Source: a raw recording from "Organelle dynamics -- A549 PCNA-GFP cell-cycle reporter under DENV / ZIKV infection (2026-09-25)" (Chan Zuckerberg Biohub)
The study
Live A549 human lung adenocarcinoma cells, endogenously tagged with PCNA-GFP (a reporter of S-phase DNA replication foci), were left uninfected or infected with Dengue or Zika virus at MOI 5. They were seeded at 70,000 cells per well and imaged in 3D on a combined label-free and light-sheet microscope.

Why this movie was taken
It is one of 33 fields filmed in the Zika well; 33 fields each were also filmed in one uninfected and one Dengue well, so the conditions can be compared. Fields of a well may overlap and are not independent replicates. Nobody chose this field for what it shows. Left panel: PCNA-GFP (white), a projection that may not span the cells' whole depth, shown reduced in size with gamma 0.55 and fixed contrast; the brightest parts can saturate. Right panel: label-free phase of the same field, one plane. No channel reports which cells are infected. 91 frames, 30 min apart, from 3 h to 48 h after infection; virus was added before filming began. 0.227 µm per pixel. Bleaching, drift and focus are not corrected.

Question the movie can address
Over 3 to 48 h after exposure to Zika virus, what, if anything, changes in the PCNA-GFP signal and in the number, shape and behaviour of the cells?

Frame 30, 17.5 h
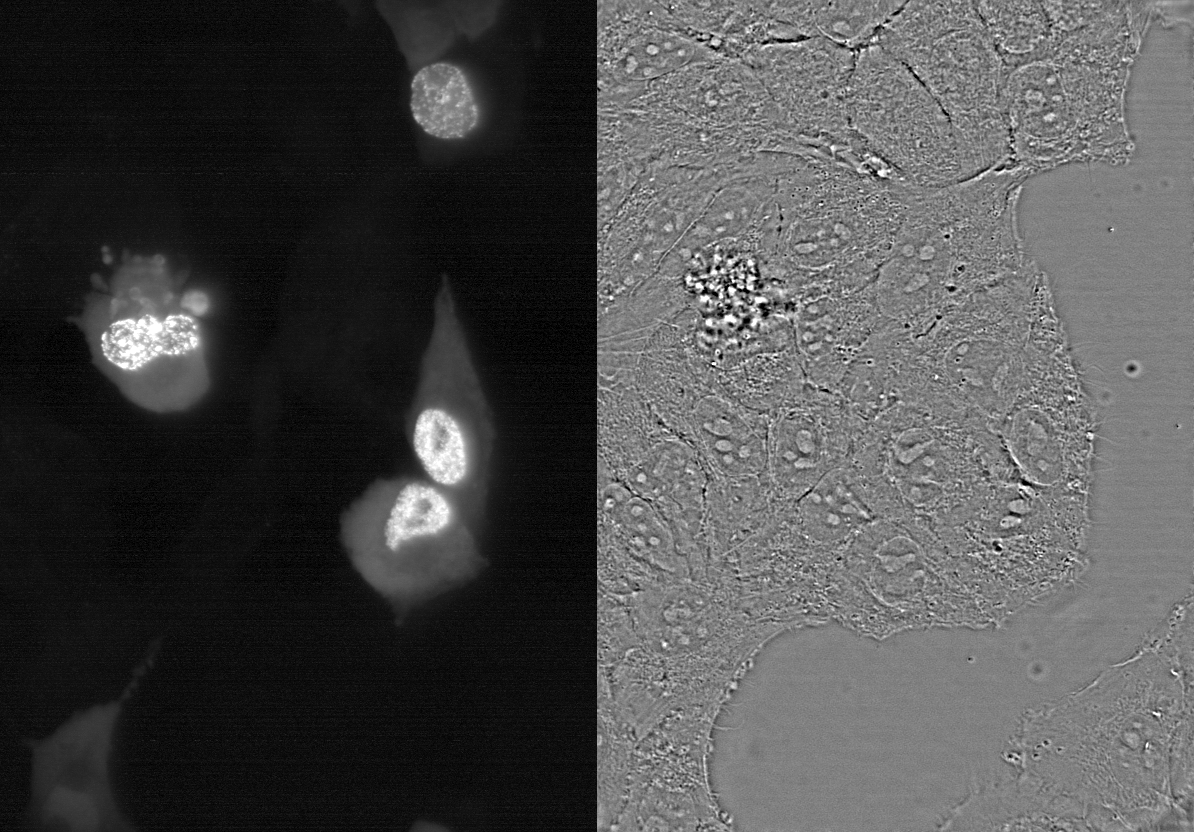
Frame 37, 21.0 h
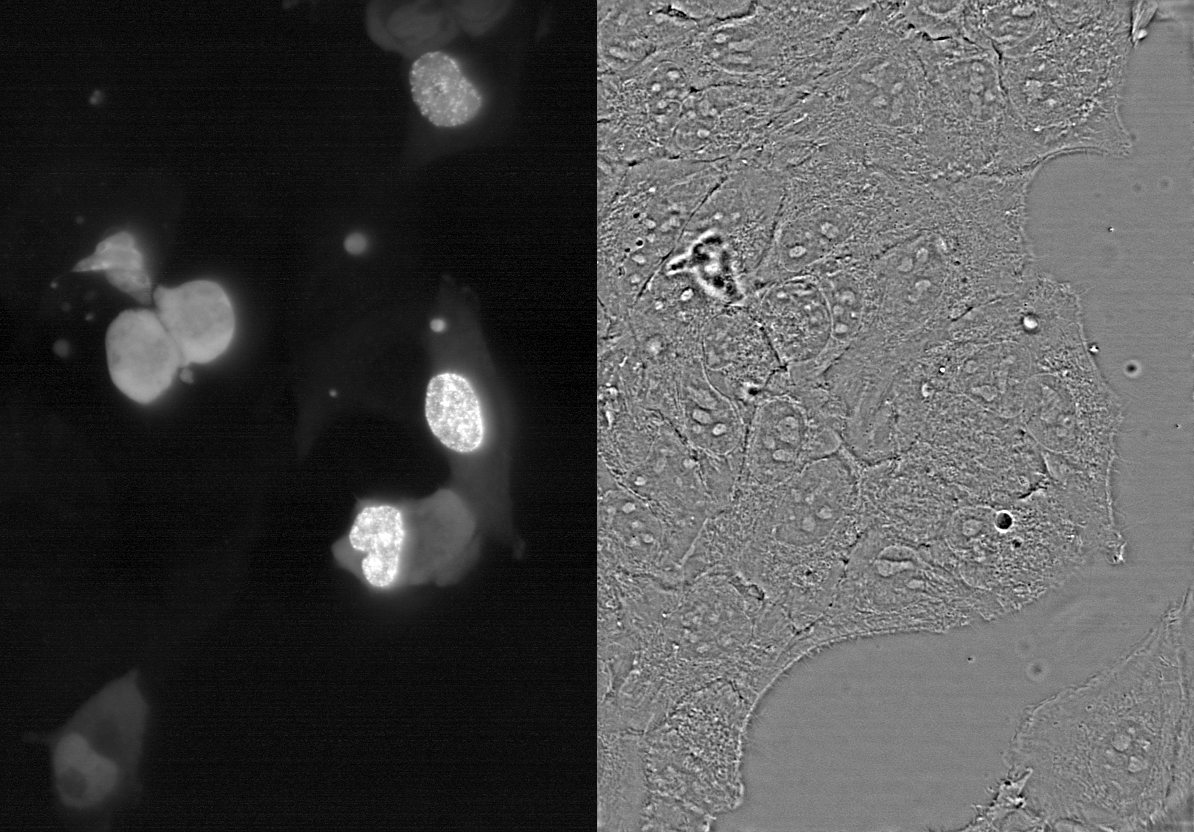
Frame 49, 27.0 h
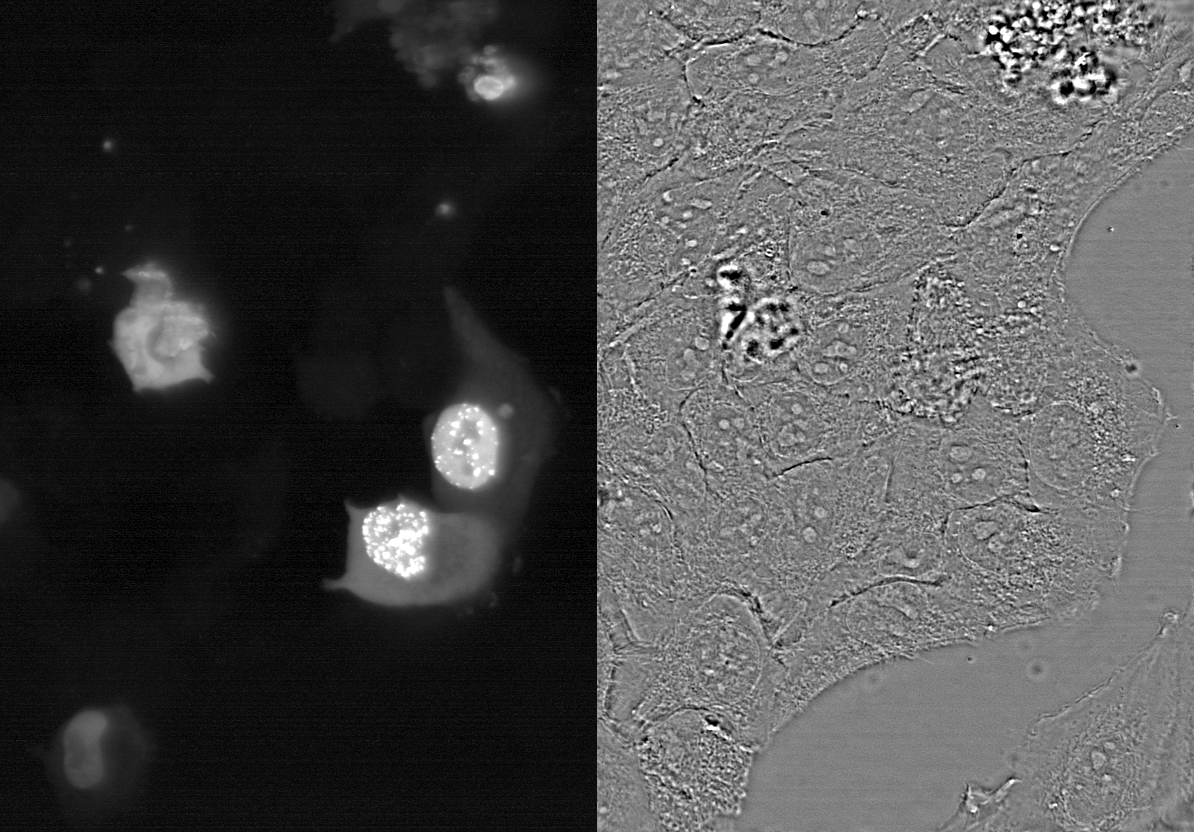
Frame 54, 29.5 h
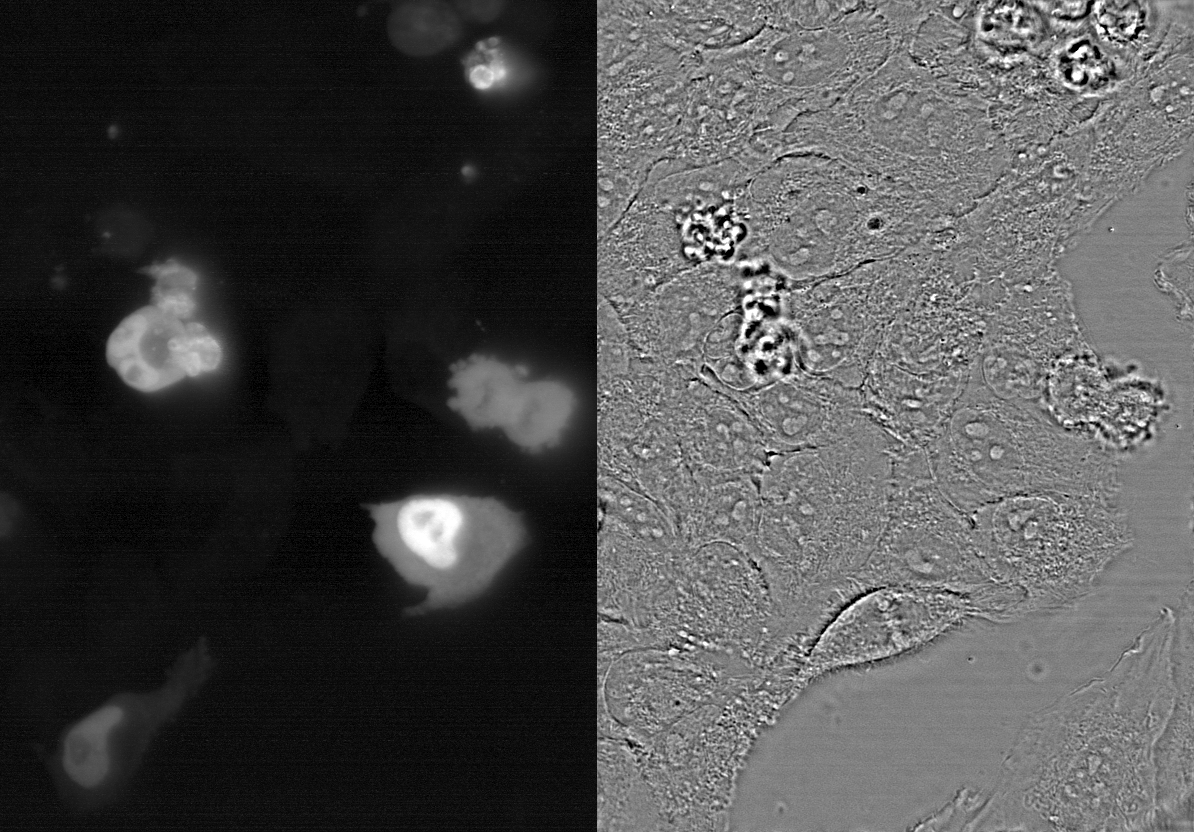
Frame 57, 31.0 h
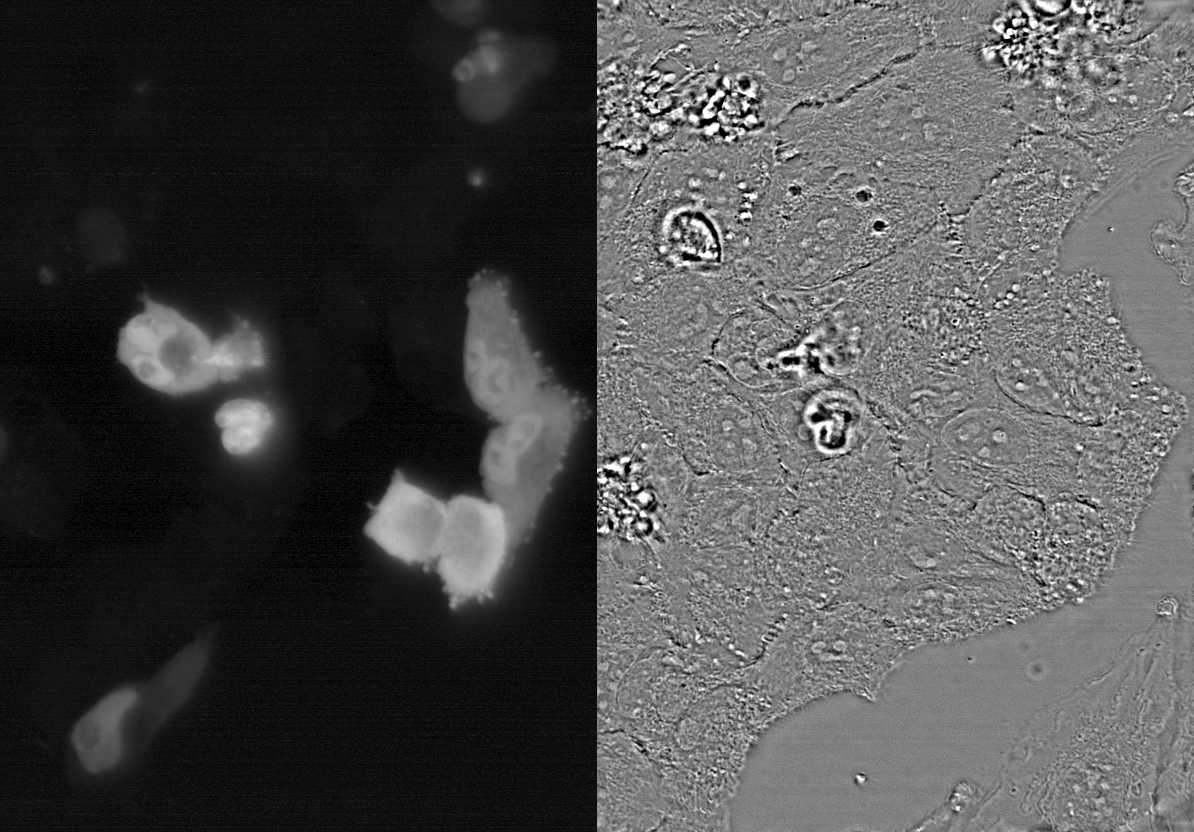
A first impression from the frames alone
No PCNA-bright cell is seen to start a new S phase after about 15.5 h, although cells already replicating finish and divide. Seen: focus onset is caught at about 8.5 h (interior cell), 14 h and 15.5 h (edge cells). The nuclei already in foci carry on, and the interior and edge cells complete coarse late patterns and divide at 20-30.5 h. No PCNA-bright cell born during filming shows foci: the lower-corner cell for about 17 h, the upper-margin daughters until death, the interior daughters for 4-11 h, the edge daughters for about 17.5 h. Inference: the block may act at G1/S entry, with elongation spared, rather than as a general S-phase stall. A long G1, crowding or the small number of lineages are alternatives. The one long S phase at the upper margin does not fit a pure entry block.

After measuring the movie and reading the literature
Zika-exposed daughter cells not seen starting DNA replication
In the Zika well, none of 16 bright daughter cells born after the first two hours of filming was seen to begin copying its DNA, against 18 of 38 in two uninfected fields, but two older Zika-well cells did start at 17.5 and 20 hours, many daughters died early, and no test shows that the virus or a specific block is the cause.

The strongest statement I keep is a count: in three Zika fields, 0 of 16 PCNA-bright daughters born from frame 5 on were seen to enter S, against 18 of 38 in two uninfected fields. It concerns bright cells in one well per condition. That the virus causes it, or that cells are held at G1/S, is untested.

PCNA-GFP marks S phase clearly here: a smooth nucleus turns speckled within one frame. In the main field three onsets are caught, at 8.5, 14.0 and 15.5 h, and none later. Those three cells finish S in about 11-13.5 h, near the 13-15.5 h of four uninfected cells, and divide. Nine later-born daughters show no foci in 115 cell-hours. The observation is right for this field.

Its time limit fails in the same well: in field 0330 cells start S at 17.5 and 20.0 h. Also, the interior pair dividing at the first frame gave one cell that entered S at 8.5 h.

Allowing for age and shuffling sibships, 5.8 onsets were expected among the 16 (p = 0.009), or 3.5 against the slower control field alone (p = 0.037). Lineages were scored by eye with the condition known, and sibships are partly guessed.

Much speaks against a specific entry block. Six of 16 daughters were followed less than 8 h, mostly because they died, and dying need not mean arrested. Long G1 is ordinary: uninfected daughters stay smooth for 23.5 and 31 h, and of controls born after 28 h only 4 of 22 enter, so the four edge daughters are unexceptional. Other stages fail too: the upper-margin cell stays in foci until death, the 0330 cell spends roughly 20 h in foci and never divides, and other cells leave S and remain undivided. Nuclei without foci from 3 h on in 0343 and 0031 suggest non-cycling cells independent of infection time.

The projection may miss part of a nucleus, and reduction, compression and saturation can hide fine foci. This could affect dim, out-of-plane or low-contrast cells, notably the edge daughters. It is unlikely to remove onsets in all 16, because the same imaging shows them in controls until 43.5 h.

The best reading is a broad failure of cycling and survival, most evident in later-born daughters. The record states no result; I opened no paper, and abstract searches gave no direct precedent. The decisive test is all 33 fields per well, scored blind from the nuclear tracks, with death as a competing outcome.

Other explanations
1) Early death and short follow-up: 6 of 16 Zika daughters were followed less than 8 h. The log-rank is valid only if death is unrelated to readiness for S, which is doubtful and untested. 7 of 16 were followed at least 12 h without onset, when the control estimate is 55% entered. Contributor, about 45%.
2) Ordinary long G1, crowding or late slowing: controls contain it. Two uninfected daughters stay smooth 31 and 23.5 h, and a crowded cluster in 0087 has many at 10.5-18.5 h; of controls born after 28 h only 4 of 22 enter. The four main edge daughters are therefore unexceptional. Whole explanation: about 25%.
3) Well or clone difference: nuclei without foci from 3 h on in 0343 (one cell multinucleate) and two in 0031, too early to blame the virus readily. One well per condition. About 30%.
4) Low nuclear PCNA, out-of-plane nuclei or the projection hiding foci in a few late cells (2-4 of 16). About 10% as the whole explanation.
5) Phototoxicity or bleaching: uninfected fields keep cycling under the same imaging. Under 5%.

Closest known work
I opened no paper; only the record was read. What follows rests on titles and abstract openings from three searches, so novelty is not established. PMC8265652 (not opened): Zika triggers an unfolded protein response in A549, with induction of a growth-arrest/DNA-damage gene; same virus and cells, no cell-cycle tracking in the part seen. PMC10734451 (not opened): thapsigargin ER stress and G1 arrest; a possible route, no virus. PMC5364389 (not opened): damage in the mother's S phase raises p21 and arrests daughters in G1; same mother-to-daughter logic, no virus. PMC9937006 (not opened): coronavirus-induced S and G2/M arrest; different virus. What may be left as new is only the single-cell description: Zika-well A549 daughters, followed by PCNA, not seen entering S.

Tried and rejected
Automatic tracking alone was rejected for counting: it missed G1 nuclei with bright cytoplasm and picked up granular dead cells, so births and onsets were set by eye, knowing the condition, with the texture trace as a check where a track existed. Follow-up times are accurate to about 1 h at best; some sisters outside the frame or not visible were left out in both conditions. The first segmentation run gave no output. Rejected: a 15.5 h cut-off for the well; a general S stall in the three main lineages; repeated frames or background drift. The edge-daughter comparison (p = 0.036, 1.1 expected, 2 mothers) is not relied on.

